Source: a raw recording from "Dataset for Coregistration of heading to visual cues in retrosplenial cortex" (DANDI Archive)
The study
Awake mice are head-fixed under a two-photon microscope in an air-floated circular chamber with visual cues on its wall. A motor turns the chamber and the mouse walks along with the floor, so its heading relative to the cues changed while its head stayed still. The authors ask how retrosplenial cortex aligns the sense of heading with visual landmarks.

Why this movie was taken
It is one of many recordings made to relate calcium activity to heading; nobody chose it for what it shows. Female mouse SKKS090 (TITL-GCaMP6s, Slc17a7-Cre) expresses GCaMP6s, brighter when a neuron fires, in excitatory neurons; cell bodies and neuropil are imaged. One grey fluorescence panel, 2.18 µm per pixel, about 830 µm across. 180 frames, 0.3 s apart (0 to 53.7 s), each averaging 3 raw frames with 2x2 binning and light smoothing, so fast events are blurred. Timing assumes 10 raw frames/s; one file field says about 20. Chamber still 0 to 3.8 s, then turning at about 19 degrees/s to the end; heading starts at 87 degrees and returns there at 22.7 and 41.4 s. Whether the lights were on is not recorded. Contrast is fixed; motion and bleaching are uncorrected; the clip is an excerpt.

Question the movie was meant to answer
Does the activity of individual retrosplenial neurons relate to chamber movement or to the mouse's heading, and if so, how?

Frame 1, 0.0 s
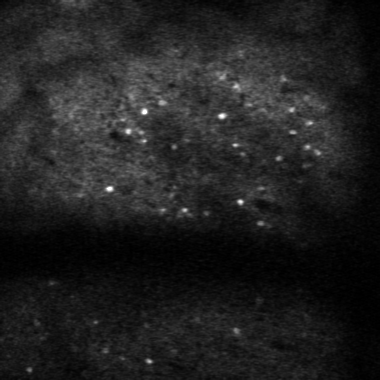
Retrosplenial cortex lies on the midline and combines visual input with head-direction signals from the anterior thalamus and hippocampal formation, and in other work some of its neurons fire only over a limited range of headings. Here its excitatory neurons carry GCaMP6s, which brightens when spikes let calcium into the cell and fades over a second or more, so each soma reports roughly its last few seconds of firing. The neuropil, a mesh of dendrites and axons, reports pooled activity. The broad dark band is probably the superior sagittal sinus absorbing light over the midline, with a hemisphere on either side; smaller dark gaps are probably vessels.

The chamber is still, with heading at 87 degrees. A few dozen scattered somata stand out from dim, diffuse neuropil, and only a handful are very bright, while most of the excitatory neurons that must be present blend into the background. That fits sparse firing, but one frame cannot separate a firing cell from one with high resting calcium or heavy expression. Rotation will test this: a movement-driven cell should change at onset and stay changed, whereas a heading-tuned cell should flare and fade, then flare again at the same heading about 19 s later.

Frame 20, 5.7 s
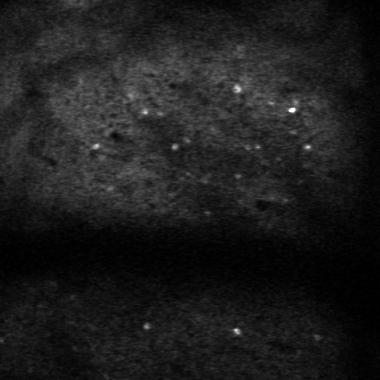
Most of the bright neurons were not simply heavy expressers, because their GCaMP6s signal falls over about 3 s while the chamber is still. The gradual fade fits calcium clearing and the sensor's slow decay after firing that probably occurred just before the clip. Because heading stayed at 87 degrees throughout, heading alone cannot explain the fade.

A different sparse set takes over, partly before the turn. One soma near one end of the better-lit hemisphere, and another some 430 µm away along the midline axis, brighten by 1.8 to 3.0 s, so rotation did not trigger them; spontaneous activity or a change in arousal could have. At onset, 3.9 s, a third soma far from the midline more than doubles within one 0.3 s step and peaks by 4.5 s, while one that had faded partly recovers, making both candidates for movement or heading responses. The heading has now turned only about 32 degrees, too little to tell these apart. Focal shift explains little before the turn, because after an initial slip of about 1.5 µm the tissue stays within about half a micrometre from 0.9 to 3.6 s while neurons change in opposite directions. The neuropil shows no comparable surge.

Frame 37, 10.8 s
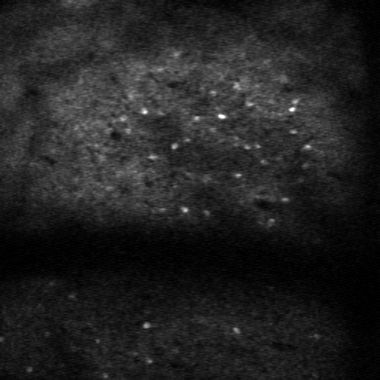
Active neurons are handing over to one another as the chamber turns, a pattern that heading-tuned cells with different preferred directions could produce. One soma in the better-lit hemisphere jumps in brightness at 6.3 s, about 45 degrees into the turn, holds through about 9.0 s, then fades. A second, some 170 µm away, appears at 7.5 s and is very bright by 9.0 s and still at 10.8 s, while one near the midline rises more gradually. Both of the first two were also very bright at 0.0 s, with the chamber still and heading 45 degrees or more away, so neither is confined to the heading at which it fires now. Meanwhile two somata bright at 5.7 s dim, so a shared movement signal cannot explain every cell.

Other somata stay lit across nearly 100 degrees of rotation, which suits movement-related firing, broad tuning or high resting calcium. More cells become faintly visible at 10.8 s, but the neuropil and both hemispheres brighten by about 15% in the same 0.6 s, so a tissue or light-path change probably contributes. GCaMP6s decay stretches each response, so firing ranges are probably narrower than they look. One pass cannot exclude spontaneous firing; if the first cell follows heading, it should flare again near 25 to 28 s.

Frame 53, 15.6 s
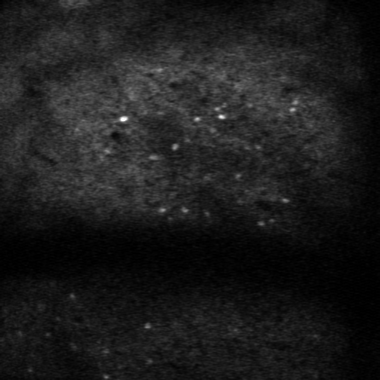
Active neurons keep handing over as the chamber passes about 130 to 225 degrees of rotation, and one cell is becoming the brightest in the field. A soma in the better-lit hemisphere, beside a small dark vessel gap, brightens by 11.7 s, falls to about half by 12.9 s, then climbs again from 13.5 s to a stronger level near 14.7 s and remains bright. Its GCaMP6s signal implies renewed firing across some 75 degrees of turning, perhaps broad, irregular tuning or bursts unrelated to heading. The dip is weak evidence for two separate preferred headings, because neighbours and a soma some 160 µm away brighten near 11.4 s and 14.7 s and dip between, so tissue movement probably deepens it.

A nearby soma that was bright at 10.8 s fades by 13.2 s, and one across the midline also dims, whereas another stays bright through 14.7 s, favouring sustained drive or broad tuning. These opposite changes leave uniform movement drive explaining little. If this cell has two preferred headings, its double burst should recur near 30 and 33 s with a quiet period between turns.

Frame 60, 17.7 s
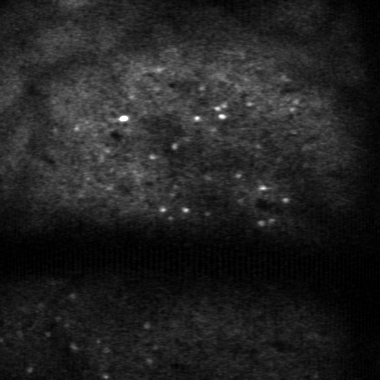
One excitatory neuron newly joins the active set while most of the others keep their GCaMP6s signal, so the handover continues more slowly. This soma, next to a vessel gap near the midline, is barely detectable at 15.6 s, emerges by 16.2 s and is brightest around 17.4 s, roughly 235 to 258 degrees into the turn. The climb over about a second fits calcium building up through repeated spikes. If heading drives it, it should rise again near 35 to 36 s.

The brightest soma, beside the small vessel gap, remains lit across another 40 degrees. It was faint until about 11 s, so continued firing explains it better than high resting calcium or a brief, narrowly tuned burst. A neuron between it and another bright soma strengthens by 16.2 s and stays up.

Several separate somata brighten together at 17.4 s and slip back 0.3 s later as the tissue jumps by about 2 to 3 µm, so movement of the brain probably contributes and weakens any claim of synchronous firing. The neuropil shows no sustained surge.

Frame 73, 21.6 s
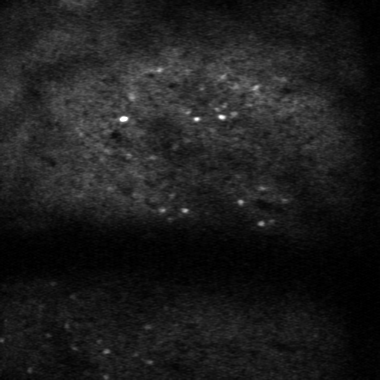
Another excitatory neuron joins the active set as the chamber nears the end of its first full turn. Its soma, beside the vessel gap near the midline, is barely visible until 18.9 s, stands out by 19.8 s, is brightest near 20.4 s (about 316 degrees of turning) and then dims, consistent with a short burst followed by GCaMP6s decay. Heading tuning predicts a repeat near 39 s. Meanwhile, two neurons on the other edges of that gap fade, so the handover is local as well as distant: neighbours need not share a firing range.

Farther from the midline, faint somata and streaks of neuropil, probably dendrites, brighten around 20.4 to 21.0 s, suggesting modest local activity. The brightest soma stays lit across another 74 degrees, which further weakens narrow tuning for it. Many somata dim together at 18.3 and 21.6 s, probably partly through focal shift, so those fades overstate any fall in firing.

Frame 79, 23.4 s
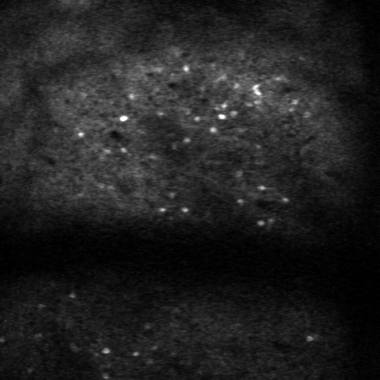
Another set of excitatory neurons is joining in as the chamber completes its first turn and heading passes 87 degrees again at 22.7 s. One soma in the better-lit hemisphere emerges by 22.2 s and is stronger at 23.4 s, the steady climb expected when repeated spikes load GCaMP6s. Farther from the midline, an oblique streak brightens from 22.5 s and an adjoining part lights up from 23.1 s, forming a curved shape about 25 µm long, probably two touching somata or a soma with its dendrite. A neuron across the midline also appears by 23.1 s.

One of the three brightest somata at 21.6 s fades meanwhile, so focal shift cannot explain everything, though it may add to the broad brightening at 23.4 s. The brightest soma stays lit.

These rises at the starting heading fit heading or landmark drive, but spontaneous firing or arousal remains possible. Heading tuning predicts that the same cells will rise again near 41 to 42 s.

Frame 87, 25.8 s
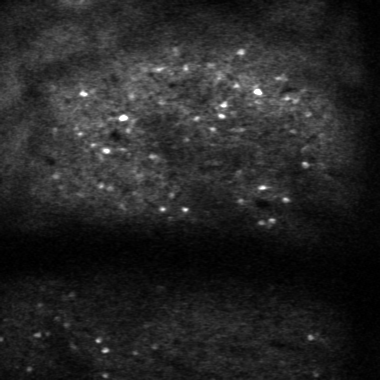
A new group of excitatory neurons fires early in the second turn, but the heading prediction made for a first-turn cell fails. The soma that jumped at 6.3 s, about 45 degrees into the first turn, stays dark throughout this interval. The neuron that jumps now, more than doubling at 25.2 s about 48 degrees past the starting heading, is a different one some 140 µm away that was silent at that phase one turn earlier.

Other joiners also argue against a single preferred heading. A soma near the large vessel gap brightens steadily from 23.7 s and strongly by 25.5 s while its close neighbour fades; this is the cell that peaked at 17.4 s, roughly 155 degrees of heading away. Another soma at the lateral edge emerges at 24.6 s, and one across the midline joins by 25.5 s.

The curved pair resolves: its oblique part weakens from 24.3 s while the adjoining soma stays bright, favouring two cells or a brief dendritic signal over one soma. Neuropil brightens by about 15% from 24.6 to 25.8 s, but so do the other hemisphere and the dark midline band, as the tissue shifts by about 1.5 µm, so part of the group's rise is probably movement. Opposite changes between neighbours still argue against a uniform movement signal.

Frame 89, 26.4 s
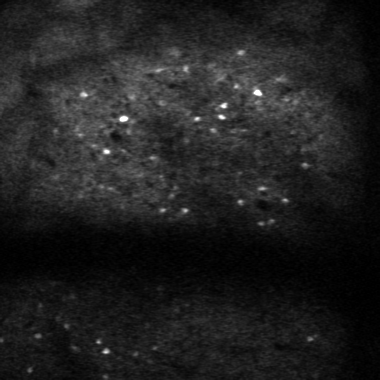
The brain probably shifts slightly in its window here, perhaps with a step or change of posture, so most of this interval's fading is weak evidence that neurons stopped firing. Many somata in both hemispheres dim together within 0.6 s, quicker than GCaMP6s usually decays. The cells also move together by about 2 µm, and a thin oblique process, probably a dendrite, becomes clearer as its neighbours blur, as expected if the focal plane has moved.

Two excitatory neurons go against this trend. A soma beside the large vessel gap near the midline brightens by 26.1 s while two others around that gap fade, and a soma next to a bright pair farther from the midline also strengthens and holds. Both may be firing more, though a soma can also brighten by moving into focus. The brightest somata persist, but the chamber turned only about 12 degrees, too little to test heading tuning.

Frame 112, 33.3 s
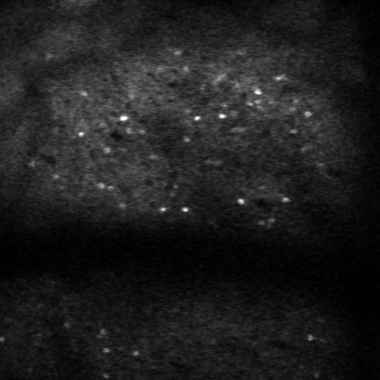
The active set turns over through about 130 degrees of rotation, with neurons dropping out at different times instead of responding together. A soma just medial to one of the brightest cells is prominent by 28.8 s, then weakens, while a close neighbour of another bright cell, which seemed to be strengthening earlier, fades by 33.3 s. A soma medial to the small vessel gap stays bright to 30.0 s and then declines, while one farther along the same hemisphere is clearly up by 28.8 s and still bright at 33.3 s. Near the midline a short oblique structure, probably a dendrite or an elongated soma, flares to a peak at 29.4 s and is about half as bright by 30.3 s, a decline that suits GCaMP6s after a burst. Two more somata emerge by about 30 to 31 s and persist.

These staggered changes could reflect different heading preferences or spontaneous firing. The cell behind the predicted double burst, beside the small vessel gap, does not repeat it: apart from a brief dip at 31.8 s it stays bright throughout, as it has since 13.5 s, about one full turn. A single narrow heading preference therefore does not fit it, although its signal is near the display ceiling and smaller bursts could be hidden. Shared dimming at 28.8 and 33.3 s is probably partly movement, so small declines then mean little.

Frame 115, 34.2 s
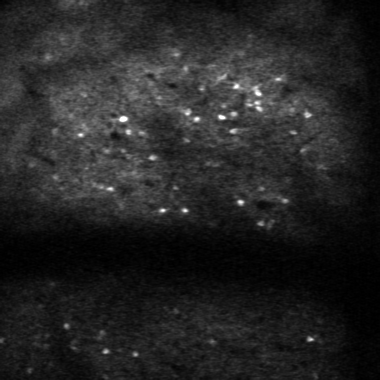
The brain has probably moved again in its window, bringing other excitatory neurons into the imaging plane, although some may also have started firing. A dozen or so somata far from the midline, in the better-lit hemisphere, start to brighten by 33.9 s and jump at 34.2 s. GCaMP6s can rise that fast during a burst, so speed alone does not exclude a shared response to movement or arousal. However, small vessel gaps and the oblique process sharpen at the same moment, the tissue shifts by about 2 µm, and several other somata fade. In one touching pair near the midline the cells swap, one dimming as the other brightens.

The neuropil brightens by about 20% in 0.6 s, but so do the other hemisphere, the vessel gaps and the dark midline band, where almost nothing is labelled. That points to a change in the tissue or light path shared by the whole field, not to a surge of axons and dendrites. The brightest somata persist. The chamber turned only about 17 degrees, so simultaneous rises say little about heading tuning. If neurons truly fired, their signal should decay over a second or more; an abrupt return would favour motion.

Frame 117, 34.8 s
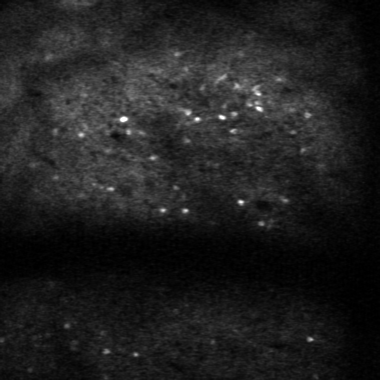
The brightening at 34.2 s now looks like a mixture of tissue movement and firing by a few excitatory neurons. The neuropil returns to its earlier level by 34.8 s, as do the vessel gaps and the dark midline band, so the part shared by the whole field is probably not neural. The somata that jumped do not return abruptly: as a group they keep about three-quarters of their 34.2 s signal at 34.8 s, a smooth decline that suits GCaMP6s decay as well as a slow return to focus. The tissue also stays within about half a micrometre of its new position over this interval, so the plane has not simply slipped back.

The cells differ. In the lateral cluster, one soma more than triples at 34.2 s, is stronger still at 34.5 s and holds at 34.8 s while its neighbours weaken; it probably fired. Another soma between that cluster and the midline triples and has lost only a fifth by 34.8 s. Dimmer somata across the midline fall back sooner, as expected if movement dominated there. The brightest somata persist, so their high calcium is robust to these shifts.

The chamber turned only about 11 degrees. No soma bordering the large gap near the midline clearly rises, but the predicted 35 to 36 s repeat is only just due.

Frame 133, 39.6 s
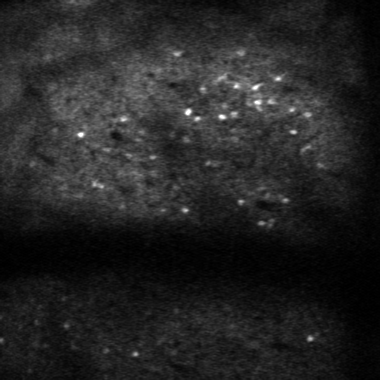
One excitatory neuron probably slows its firing while others take over, as the chamber turns another 91 degrees. The soma beside the small vessel gap, brightest of all at 34.8 s, fades from about 36.5 s, loses about a third of its signal by 38 s and nearly half by 39 s, slower than GCaMP6s decays by itself, so its firing probably wanes and does not stop at once. The gap stays sharp and a soma farther along the hemisphere strengthens by 37.5 s, so focal shift alone is unlikely. This is the cell that has been lit since about 13.5 s, so high resting calcium cannot explain it, and it stayed bright for more than one full turn, which a single preferred heading cannot explain either.

A soma between the small gap and the lateral cluster also brightens strongly by 37.8 s, although it dips and recovers with the tissue movements. Of two neighbours near the midline, one fades by 38.1 s while the other persists. In the lateral cluster, different somata are bright at 39.6 s, but shared dimming at 37.2 and 38.7 s suggests movement contributes.

Around the large gap, neither heading prediction holds. The cell that peaked at 17.4 s stays dim through 35 to 36 s, and the cell that peaked at 20.4 s is declining near 39 s.

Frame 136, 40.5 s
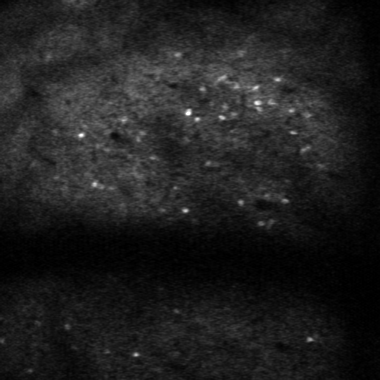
The brain has probably shifted again in its window, so the broad dimming across this short interval is poor evidence that these excitatory neurons stopped firing. In the lateral cluster, one soma loses signal through 40.2 s and rebounds at 40.5 s, just as another close by, bright until then, drops by about a quarter within 0.3 s. The tissue moves by about 1 µm between 39.6 and 39.9 s, and neuropil dims by some 12% over the interval, so small changes then mean little.

One neuron in that cluster fades more steadily from 39.6 s, which could be calcium clearing after a burst, though movement may add to it. Two faint somata on the lateral-cluster side of the small vessel gap brighten at 39.9 s and weaken by 40.5 s. One of them was hardly detectable before and is still well above that level, and its fall over 0.6 s is compatible with GCaMP6s decay, so it may have fired briefly; the other rises less and follows the shared dimming. The brightest soma stays lit, and the neuropil shows no surge.

The chamber turned only about 17 degrees and is still about 17 short of the starting heading, so the repeat predicted for 41 to 42 s remains untested.

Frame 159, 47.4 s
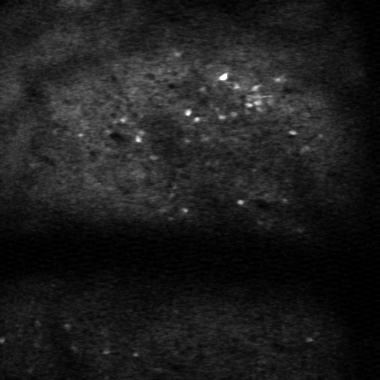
The active set turns over again through about 131 degrees of rotation, with two excitatory neurons joining as others drop out. A soma beside the small vessel gap, weakly lit since about 40 s, doubles at 42.9 s and stays bright, even while many cells dim at 43.8 s, so it is probably firing more. At the lateral edge, about 75 µm from the lateral cluster, an oblique soma is modest until 44.4 s, jumps at 44.7 s, about 63 degrees past the starting heading, and becomes one of the brightest cells. It is not the cell that appeared at 7.5 s, two turns earlier, which lies nearly 90 µm away; the oblique soma was faint then, so this is no repeat of a heading response.

Meanwhile, a soma on the other side of that gap holds to 44.4 s and then fades, and another nearer the midline fades earlier, ruling out uniform movement drive. The return to the starting heading at 41.4 s does not bring back the first crossing's set. Three of the somata that rose near 22 to 23.5 s remain dark at 41 to 42 s; the oblique part of the curved pair and the cell across the midline are lit, but they were already bright and show no new rise, so that prediction largely fails. Shared brightening at 46.2 s, partly reversed by 47.4 s, is probably partly movement.

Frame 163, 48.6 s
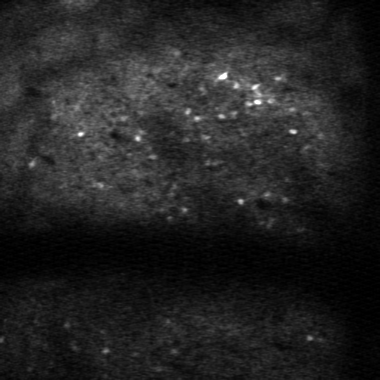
Some excitatory neurons probably resume or start firing as another slows, although a slight tissue shift exaggerates the turnover. A soma about 75 µm from the small vessel gap, on the side away from the lateral cluster, is weak through 48.0 s, then about doubles at 48.3 s and strengthens at 48.6 s, as expected when a burst loads GCaMP6s; it is the cell that was bright until about 45 s, so this is a return and not a first appearance. Farther along the hemisphere, beside another gap, a soma that was faint at 48.0 s brightens about fourfold by 48.6 s. In the lateral cluster, one soma also strengthens from 48.3 s. Between the small gap and that cluster, a bright soma falls to about half between 47.1 and 48.3 s while its close neighbour stays steady, so calcium clearance after firing explains it better than focal shift.

Faint somata around the large midline gap are weaker evidence, because they emerge just as that gap sharpens and the tissue moves by about 1 to 2 µm.

The chamber turned only 23 degrees, to about 137 past the starting heading. The cell that resumes was dim at this phase of the first turn but lit in the second, so the phase match is inconsistent.

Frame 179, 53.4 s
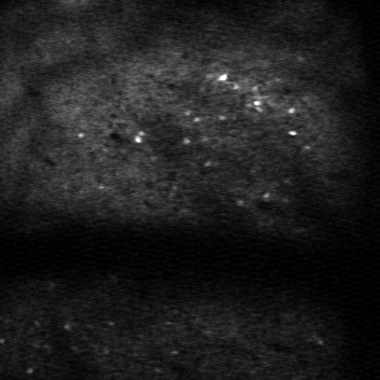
Excitatory neurons in the lateral cluster probably fire a burst that also lights a dendrite. A thin, roughly 40 µm process appears by 49.5 s, and a soma just medial to it is strong by 50.1 to 51.0 s, about 165 to 180 degrees past the starting heading. Both fade over the next 2 to 3 s, as expected when calcium clears, though focus may contribute.

The handover continues elsewhere. Beside the large midline gap, one soma is brightest from 49.2 to 49.8 s and slowly fades, while another on that gap's edge strengthens by 52.8 to 53.4 s, opposite changes that a focal shift explains poorly. A soma touching the bright cell beside the small gap climbs from 49.5 s, peaks near 50.4 to 50.7 s and has lost about a third by 51.9 s. Two others join by 51.9 s and stay lit; one, near the end of the hemisphere, was bright before and during the start of rotation.

The soma that resumed firing at 48.3 s now dims and recovers, so movement may explain part of that rise. Staggered responses argue against uniform movement drive, but the cells lighting here did not light reliably at this phase of the earlier turns, so diverse heading preferences are not established.

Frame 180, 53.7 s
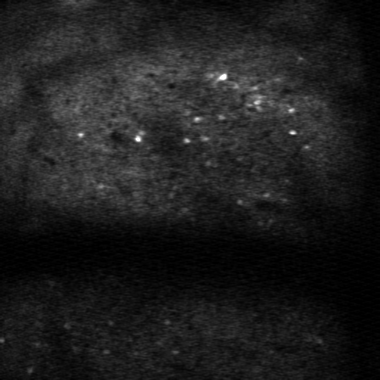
The brain has probably slipped slightly in its window again, so this last 0.3 s says little about new firing. The main soma of the lateral cluster and the soma on the edge of the large midline gap both lose over a quarter of their signal at once. At the same moment a vessel gap near the brightest soma sharpens, the gap beside the small-gap pair blurs, and the tissue moves by about 1 µm. Next to the brightest soma, a compact spot gives way to a thin curved process, probably a dendrite now in focus. Three somata between the cluster and the small gap brighten, which could be firing but fits the same shift.

The brightest somata persist. The chamber turned only about 6 degrees. Over the whole clip, staggered, sparse activity argues against one uniform movement signal, but movement-driven subsets remain possible. The active set also fails to return when a heading returns: its resemblance to earlier moments keeps falling with time, with no recovery one turn later. Tuning in a minority of cells remains possible and would need traces corrected for motion and depth over many more turns.

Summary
Retrosplenial excitatory neurons fired sparsely, and the active set kept changing. GCaMP6s follows calcium entering with spikes and decays over about a second, so each bright soma reports recent firing. With the chamber still and the tissue steady, several neurons bright at 0.0 s faded within 3 s while others brightened, so turnover began without rotation. After turning began at 3.9 s, somata rose at different times, about 3.9, 6.3, 9.0, 17.4 and 20.4 s in the first turn, with further handovers later. Some stayed active for long periods. One soma beside the small vessel gap was faint until 11 s, stayed bright from about 13.5 to 37 s, then faded. Late on, a burst at 49.5 to 51 s lit a soma and probably a dendrite in the lateral cluster. Once turning began, the tissue jerked by 1 to 3 µm about every 2 s, probably with steps or posture changes. The whole field brightened by 5 to 20% around these jerks, including the vessel gaps and the dark midline band, so these shared changes, as at 25.8 and 34.2 s, were probably mostly not neural.

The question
The movie answers partly for movement and gives no evidence of heading tuning. Staggered and opposite changes rule out one signal shared by all neurons at rotation onset: over the first 2 s or so of turning, about as many somata dimmed as brightened, although one neuron more than doubled exactly at 3.9 s, so movement-driven subsets remain possible. In other work most mouse retrosplenial neurons follow angular head velocity, mainly through vestibular input [PMC8823706]; here the head stays still, which may be why no common rotation signal appears. For heading, the specific repeats failed. The soma that jumped at 6.3 s stayed dark at 24 to 28 s, and the soma that jumped at 25.2 s is a different cell. The soma that peaked at 17.4 s peaked again at 25.5 s, about 155 degrees of heading away, and not at 35 to 36 s. The 20.4 s cell did not peak near 39 s. Across the brightest hundred or so somata, the activity pattern grew steadily less similar with time and did not recover after one turn; a single preferred heading in about a fifth of them should have shown. This does not exclude a small tuned minority, and about 10% of mouse retrosplenial neurons were classic head direction cells in other work [PMC8823706]. Slow drift in depth could also carry tuned cells out of the plane between turns.

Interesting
1. The soma beside the small gap stayed bright from about 13.5 to 37 s, some 450 degrees and more than one full turn, then faded. A single heading preference cannot explain it, nor can high resting calcium, since it was faint before. A slow internal state, repeated bursts or slow drift in depth could. I am confident of the change and unsure of the cause. Faster imaging with pupil and walking records and depth tracking would test it.

2. Two neurons very bright at 0.0 s are not distinct at 40.5 s, although heading differs by only about 17 degrees. One of them had fired again at 6.3 to 9 s during rotation, so stillness alone does not drive it. Arousal, an earlier event or loss of focus remain possible. Confidence is moderate. Repeated stops at several headings, with depth tracking, would separate these.

3. The lateral cluster shows more bright somata at 33.3 and 40.5 s than at 17.7 s, yet its members alternate. Shared input with local competition is a guess, and tissue movement may contribute, so confidence is low. Volumetric imaging, then silencing local inhibitory neurons, could test whether they compete.

